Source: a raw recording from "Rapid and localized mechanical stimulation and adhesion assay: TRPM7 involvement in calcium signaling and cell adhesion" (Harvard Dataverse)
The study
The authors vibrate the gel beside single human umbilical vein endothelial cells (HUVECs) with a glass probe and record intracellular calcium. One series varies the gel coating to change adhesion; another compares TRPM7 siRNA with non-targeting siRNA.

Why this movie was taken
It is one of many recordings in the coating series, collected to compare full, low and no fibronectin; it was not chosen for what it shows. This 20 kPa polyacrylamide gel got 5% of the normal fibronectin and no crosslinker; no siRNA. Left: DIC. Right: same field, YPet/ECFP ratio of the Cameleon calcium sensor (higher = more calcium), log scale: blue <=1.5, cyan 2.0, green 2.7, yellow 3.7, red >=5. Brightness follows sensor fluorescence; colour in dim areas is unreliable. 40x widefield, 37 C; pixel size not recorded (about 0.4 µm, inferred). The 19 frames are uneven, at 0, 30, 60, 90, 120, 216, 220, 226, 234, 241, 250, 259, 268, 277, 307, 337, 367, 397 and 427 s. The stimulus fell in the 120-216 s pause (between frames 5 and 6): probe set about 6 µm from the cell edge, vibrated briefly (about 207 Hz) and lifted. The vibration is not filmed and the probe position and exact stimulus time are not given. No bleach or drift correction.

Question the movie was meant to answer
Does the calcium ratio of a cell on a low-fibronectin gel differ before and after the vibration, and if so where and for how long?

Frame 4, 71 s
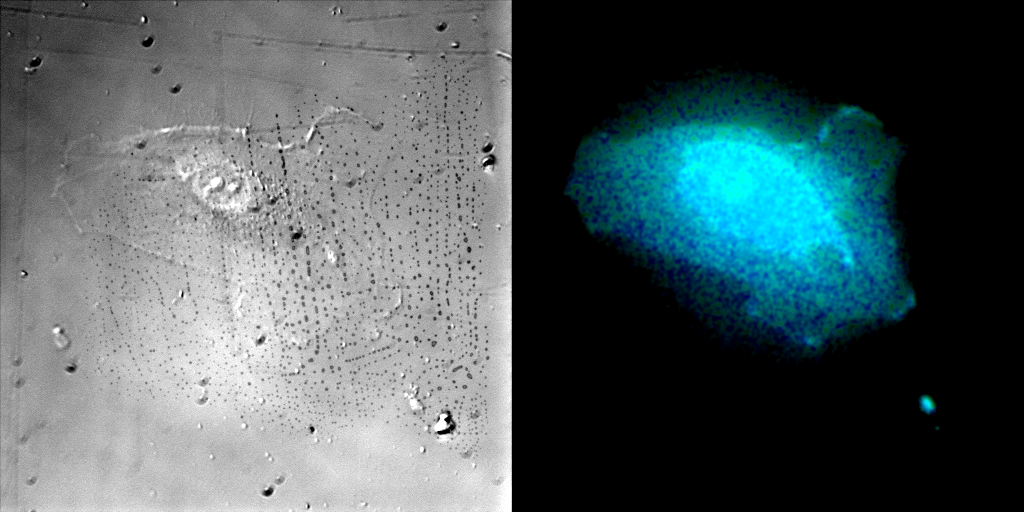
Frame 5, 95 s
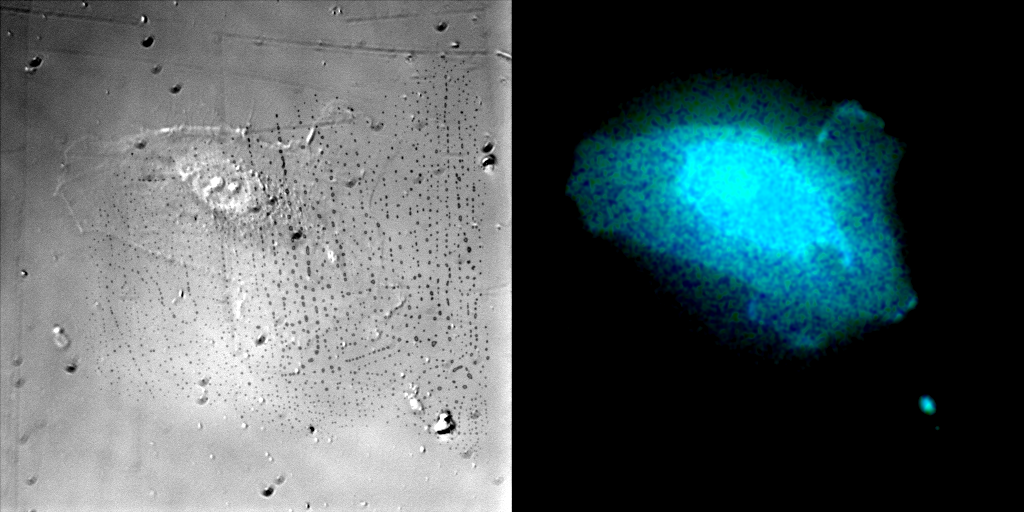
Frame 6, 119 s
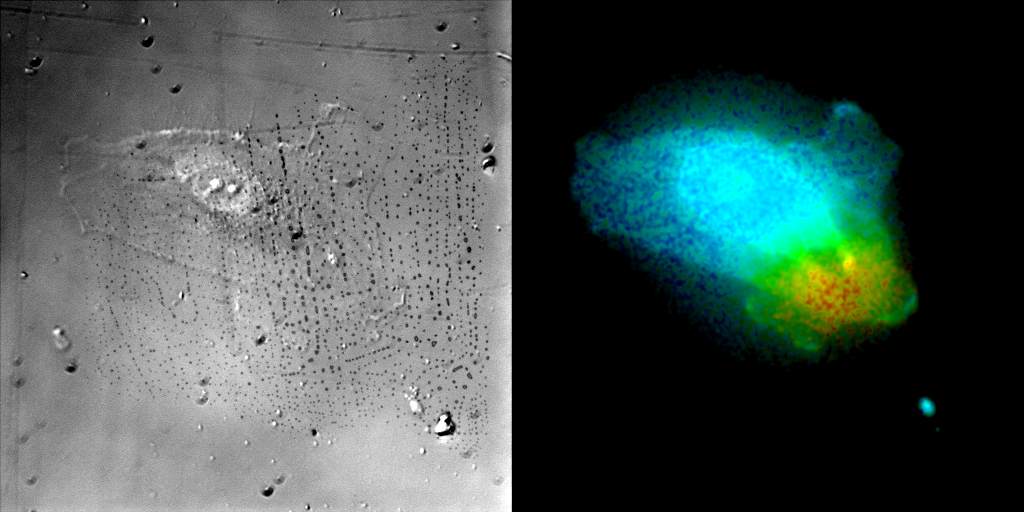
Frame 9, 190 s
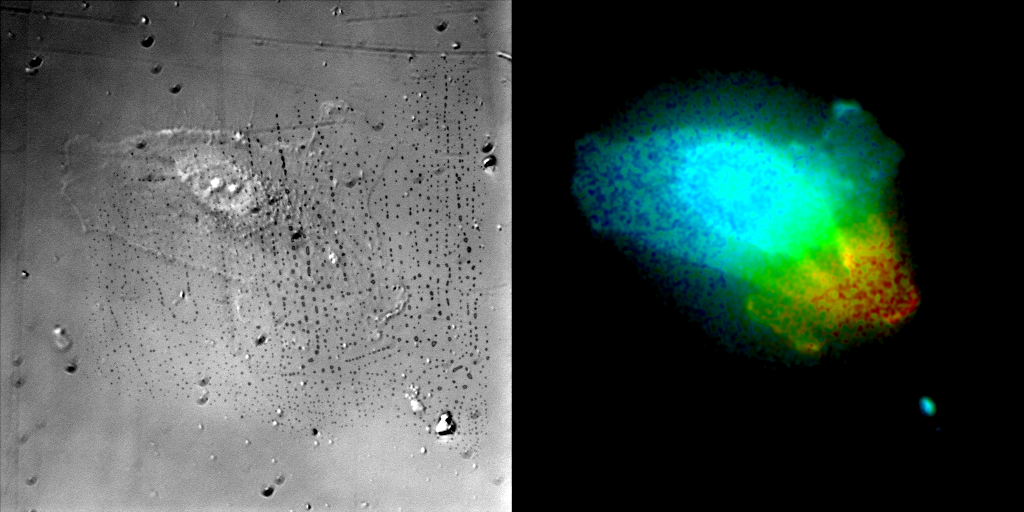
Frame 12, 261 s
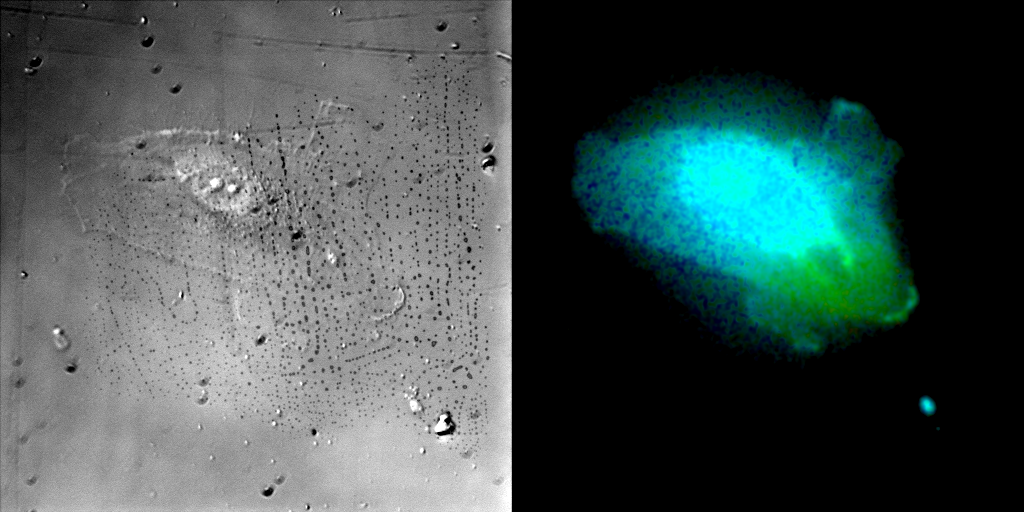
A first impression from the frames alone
Calcium rises first inside the lobe, then in the rims, and the two rims peak at different times. Seen: in the first post-vibration frame the lobe interior is highest, while the tip rim and the side lamella are much lower. Four seconds later both rims are high. The side lamella fold then declines by frames 8 to 9 while the outer tip stays near its maximum. This is not a simple inward spread from the edge nearest a probe, and the high zone shifts sideways toward the tip. Inference: entry through basal contacts or store release inside the lobe, followed by a second source or slower clearance at the tip. The probe side is unknown.

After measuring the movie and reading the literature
Calcium rises inside a lobe before its edge
In one blood-vessel cell, after the gel beside it was shaken, calcium was first highest well inside one lobe, was high at the lobe's rims four seconds later, and stayed high at the outer tip while the side rim was already falling; one of four other cells that could be tested showed a similar move from inside to edge.

The decisive tests of cause cannot be run on this movie: there are no raw channels, no probe position, no frames during the stimulus and no drugs. What can be tested is order and timing in one lobe of one cell.

That order is real in the pixels. At 216 s the lobe interior reads 3.86 while the tip fold reads 2.66 and the side fold 2.63. Four seconds later the folds read 4.00 and 3.78. By 234 s the side fold is at 3.28 and the tip fold at 4.55. The hottest point begins 55 px inside the edge, reaches within 10 px of the tip, and the last residue returns to where it began.

Processing could distort this, because the ratio is decoded from smoothed, background-subtracted colour. Dim control areas are flat in frame 6 but rise by roughly 0.1-0.25 in frames 7-9. Treating that rise wholly as background shrinks the tip's lead over the interior (frame 8: 4.06 against 3.77) but keeps the order, the different rim timing and the travelling hot zone. An offset large enough to fake the low rim in frame 6 would have visibly moved the controls. Drift, outline change and clipping are small. Exposure delay between channels remains untested.

Calcium is still being added after filming resumes: lobe excess grows 49% from frame 6 to 8, or 32% after correction, and redistribution alone cannot fill the tip. One uniform interior source also falls short at the tip. A tip source and weaker clearance at the tip fit equally well, and both miss the side fold in frame 7. Afterwards the tip loses its excess faster than the interior, 0.060 against 0.040 per second. This leans against weak tip clearance, but a lingering interior source would look the same. Basal entry and store release are therefore untested inferences, as is an unfilmed earlier event at the edge.

The pattern is not general. One of four testable other cells, also on low fibronectin, repeats the inside-to-edge shift. One uncoated-gel cell has an interior spot that stays, one fully coated cell fades in place, and one low-fibronectin cell shows the opposite order. A fifth is below the colour scale.

The source paper reports a local rise near the probe and takes one circle's maximum. The nearest earlier paper I opened, PMC3203865, shows that responses need external calcium and that stores spread them. What is left as new is the order within the responding zone: a modest detail of a known response, worth fast imaging with a recorded probe position.

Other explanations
1. One interior source, diffusion, and unequal clearance or geometry (about 0.3, within the 0.6 above). For: fits frames 7-9 as well as a tip source. Against: late decay is faster at the tip, not decisive.
2. The edge fired first in the unfilmed pause, cleared and rose again (about 0.15). For: up to 96 s unfilmed; the probe sits at an edge; one other cell is edge-first. Against: rims were rising steeply at 216-220 s and the paper says imaging resumed immediately. Not excluded.
3. Optical or processing effects: background offset, thickness, out-of-focus light, sequential exposures (about 0.15). For: dim controls rise in frames 7-9 and part of the tip's lead goes with correction. Against: order, rim timing and hot-zone movement survive correction. The donor-acceptor delay is unknown and could not be tested.
4. Rim movement: disfavoured by small DIC drift and outline change.
The remaining 0.1 is for causes not considered.

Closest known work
Nearest: PMC3203865 (opened), same laboratory, cell type and sensor family. Same: local or global rises near a vibrated probe; EGTA abolishes most responses; thapsigargin or U73122 leaves mainly local ones. Differs: horizontal vibration, probe 13 um from the edge, cell divided in thirds; no order within the responding zone in the passages read. Left as new: the interior-then-rim order and unequal rim timing, in one cell, with the shift repeated in one of four others.
PMC4337650 (opened): laser-tweezer force on mesenchymal stem cells; influx about 20 s and ER release about 100 s after force. Same: two calcium routes with different delays. Differs: method, cell type, drugs; no lobe map.
PMC4422584: the source paper (opened, above).
PMC10724422 (not opened; abstract opening only): deforming film gives fast calcium rises in epithelial cells.
PMC6060099 (not opened; abstract opening only): calcium tunnelling through the ER, a possible mechanism only.
A paper on edge-initiated endothelial waves was sought and not found.

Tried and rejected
Redistribution alone failed with and without background correction. Coarse first models did not separate one source from two (rms 0.22-0.25). Assuming a saturating sensor did not rescue one uniform source (rms 0.332 against 0.153), but with that assumption a weaker-tip-clearance model again nearly tied (0.159). Drift, rim movement, clipping and a frame-6 offset do not explain the order. My first draft called the dim areas unchanged on the strength of frame 6 only; they rise in frames 7-9, and the analysis was redone with that removed. Frame 15 peak positions and FN-D1-C7 frame 5 maxima lie at dim edges or a corner and were not used.
Tests that could not be run: raw YPet/ECFP maps, exposure delay, probe position, imaging through the stimulus, TIRF, EGTA and ER depletion.

